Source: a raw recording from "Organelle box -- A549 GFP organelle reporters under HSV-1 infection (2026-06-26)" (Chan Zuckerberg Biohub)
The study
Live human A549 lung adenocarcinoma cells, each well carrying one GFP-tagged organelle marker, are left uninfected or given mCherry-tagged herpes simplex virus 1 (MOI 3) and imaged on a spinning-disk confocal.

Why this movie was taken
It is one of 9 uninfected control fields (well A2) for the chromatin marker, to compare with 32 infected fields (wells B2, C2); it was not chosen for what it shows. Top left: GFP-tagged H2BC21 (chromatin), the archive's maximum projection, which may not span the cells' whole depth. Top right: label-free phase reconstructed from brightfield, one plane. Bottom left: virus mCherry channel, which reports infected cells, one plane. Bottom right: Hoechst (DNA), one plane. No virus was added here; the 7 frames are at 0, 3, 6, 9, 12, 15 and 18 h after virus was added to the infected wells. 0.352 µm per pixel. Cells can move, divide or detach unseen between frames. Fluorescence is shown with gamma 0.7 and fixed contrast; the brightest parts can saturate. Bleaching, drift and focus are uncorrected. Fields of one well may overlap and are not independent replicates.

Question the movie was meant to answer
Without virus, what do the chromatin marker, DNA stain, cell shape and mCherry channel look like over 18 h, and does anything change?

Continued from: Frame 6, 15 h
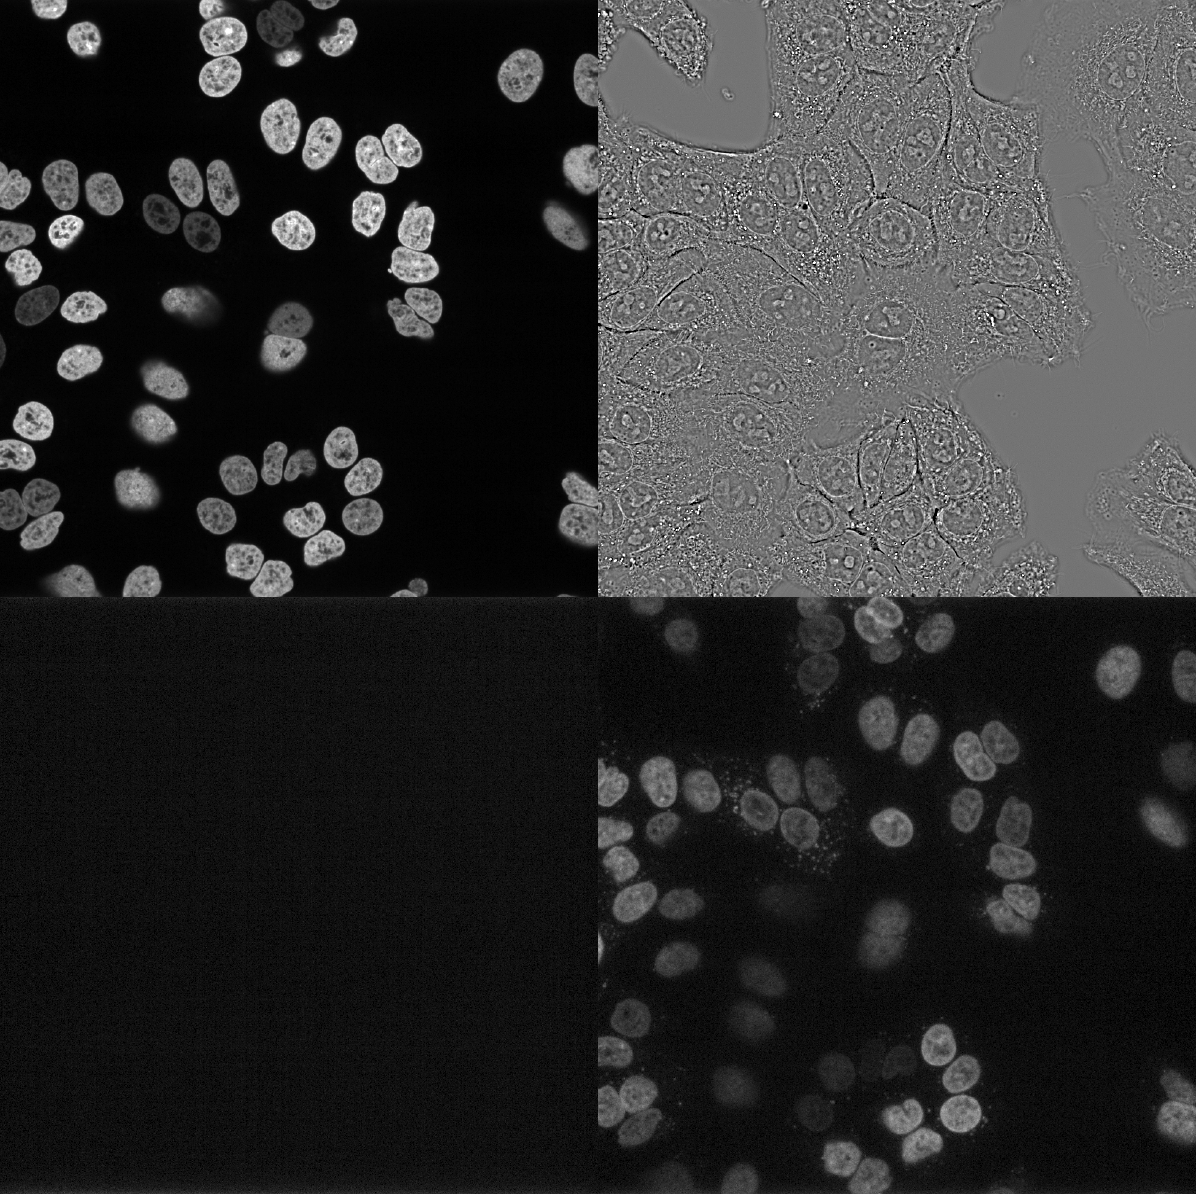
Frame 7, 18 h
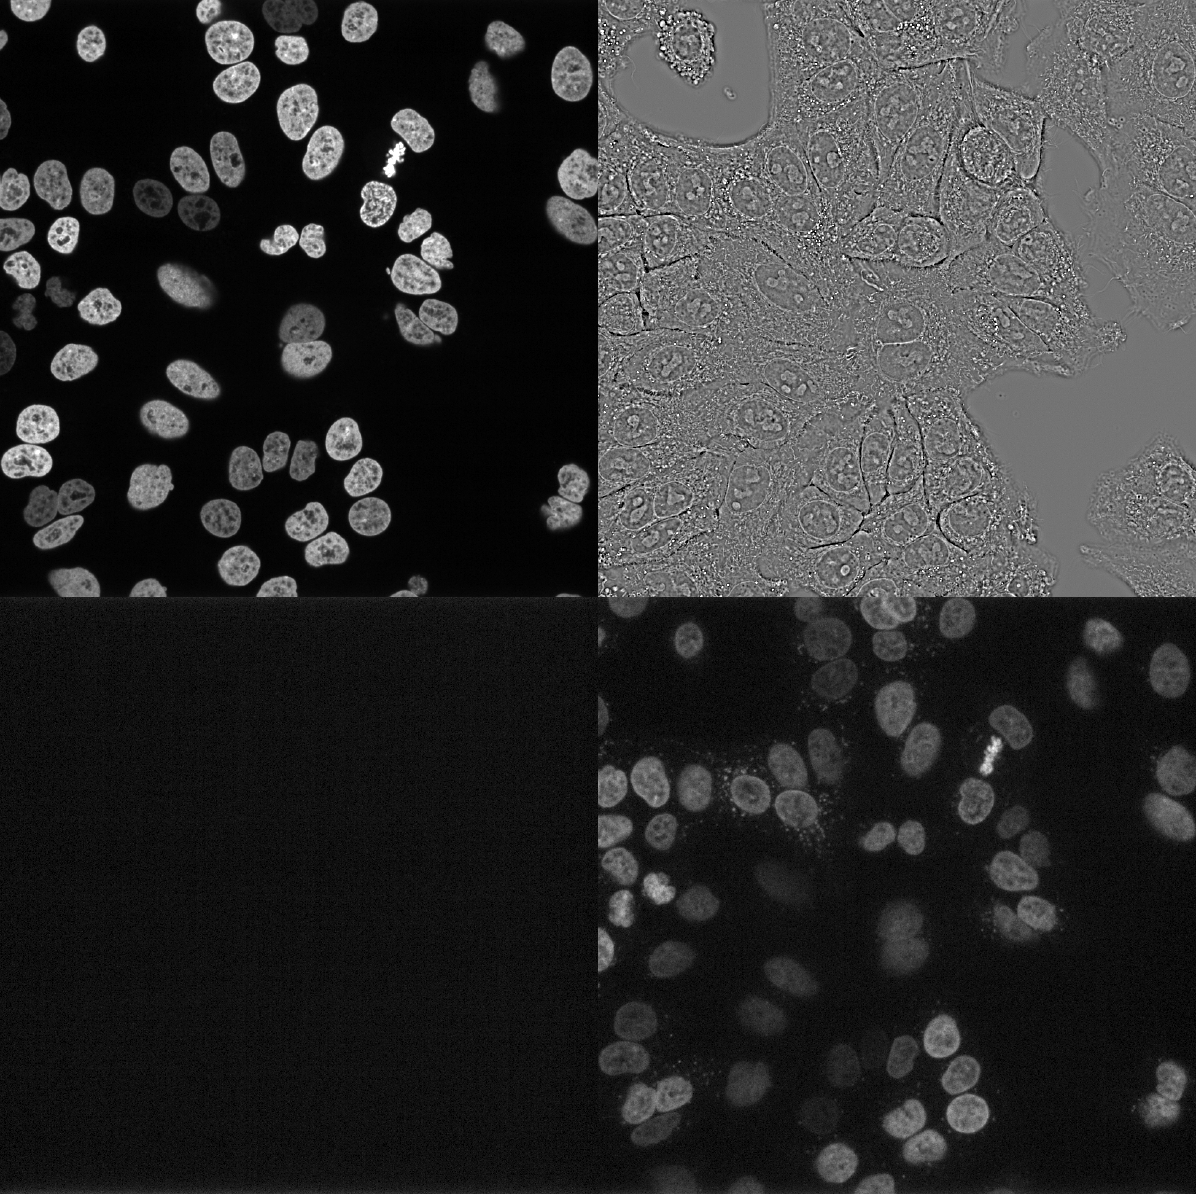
Mitosis has resumed, so the quiet field at 15 h was a lull between unsynchronised divisions. Near the central island's free edge, one cell has rounded up with its chromosomes in a single dense, edge-on metaphase plate, bright in H2B and Hoechst. It probably comes from the nucleus that had stayed two-lobed, so that shape did not stop its chromosomes gathering on one plate. The nucleus beside it has coarse, thread-like chromatin, probably prophase.

Other cells have just divided. A round nucleus in mid-island is now two small, lobed ones in separate, sharply bordered cells; a nucleus nearer the edge and one in the spread cells at the upper right were probably also replaced by pairs. At the left, an H2B-dim nucleus gave way to two knobbly, Hoechst-bright ones, probably telophase or early G1 daughters. Both remain H2B-dim, consistent with inherited low expression.

One daughter of the isolated upper-left cell has contracted, but its chromatin is uncondensed, so this is probably retraction, though early stress is possible. mCherry remains blank. Over 18 h, uninfected chromatin changed mainly through division and nuclear reshaping, with interphase nuclei keeping a distributed mesh rather than progressively collecting at the rim.

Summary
H2B-GFP sits in nucleosomes, so it follows chromatin as cells cycle between an open interphase mesh and compact mitotic chromosomes. One central-island cell, in late prophase or prometaphase at 0 h, most likely finished mitosis by 3 h. Another cell divided by 6 h. Mitoses were conspicuous at 9-12 h across the central, lower and upper islands: a cell in late anaphase or telophase stayed tethered by retraction fibres, then its daughters respread. A nucleus with outlying chromatin bodies reached probable prometaphase at 9 h and yielded two daughters by 12 h. No condensed chromosomes were visible at 15 h, but a metaphase plate and a probable prophase appeared at 18 h, as expected of unsynchronised cells sampled every 3 h. Visible nuclei rose from roughly 45 to 70, edges and migration included, and cells spread from about two thirds to nearly nine tenths of the field. Some pinched nuclei rounded out as their cells respread, while others stayed lobed. The central and lower islands advanced and merged, closing the gap between them.

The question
This field partly answers it. Without virus, chromatin keeps a distributed mesh with dark, probably nucleolar holes, and Hoechst matches it apart from puncta outside some nuclei. No interphase nuclei progressively collect chromatin at the rim: H2B near the edge stays about 1.1-1.2 times that in the interior from 0 to 18 h, whereas in two infected fields this ratio rises to 2.5-5.6. A probable prophase nucleus at 9 h briefly shows rim-bright Hoechst, so single frames can mislead. Change comes mainly from division (9, 12 and 18 h), nuclear reshaping and a filling monolayer. Rounding alone therefore cannot indicate infection, because mitotic cells round too. mCherry shows no cellular signal in any frame, while both infected fields show it by 6 h. Median nuclear Hoechst falls by about 60%, most steeply in the first 3 h, and two other control fields also dim; bleaching, focus and dye dilution cannot be separated. One field with 3 h gaps cannot give division rates or represent all controls.

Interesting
1. Two nuclei that seemed to lie in separate cells at 6 h abut from 9 h to 18 h with no clear border. The daughters may have re-merged after failed cytokinesis, or cells may overlap. From 15 h one has only about half the other's H2B signal with similar Hoechst, so they may lie at different depths, which leaves overlap open. Confidence is low. A membrane marker, z-stacks and 5-minute imaging would decide.

2. The nucleus with chromatin-containing bodies still entered mitosis, and a small body lay beside its daughters at 12 h. Micronuclei may persist or re-form through division; in HeLa cells under replication stress, micronucleated cells that divide more often yield additional micronuclei than clean daughters (PMC2851613). Confidence is moderate for micronuclei and low for inheritance, since the body was not distinct at 15 h. Lamin and centromere labels with faster tracking would test it.

3. H2B and Hoechst brightness do not match: two touching pairs stay H2B-dim with ordinary or bright Hoechst, while the lower island's compact cell starts at roughly a sixth of typical Hoechst with near-ordinary H2B, and its probable daughters and, less strongly, a dividing neighbour are also dim. Variable transgene expression probably explains the first. Dye efflux, reported in a minority of A549 cells with high ABCG2 (PMC6000669), might explain the second, but Hoechst is one plane and one daughter brightens by 18 h, so confidence is low. Hoechst z-stacks with an ABCG2 inhibitor, then a DNA stain after fixation, would test it.

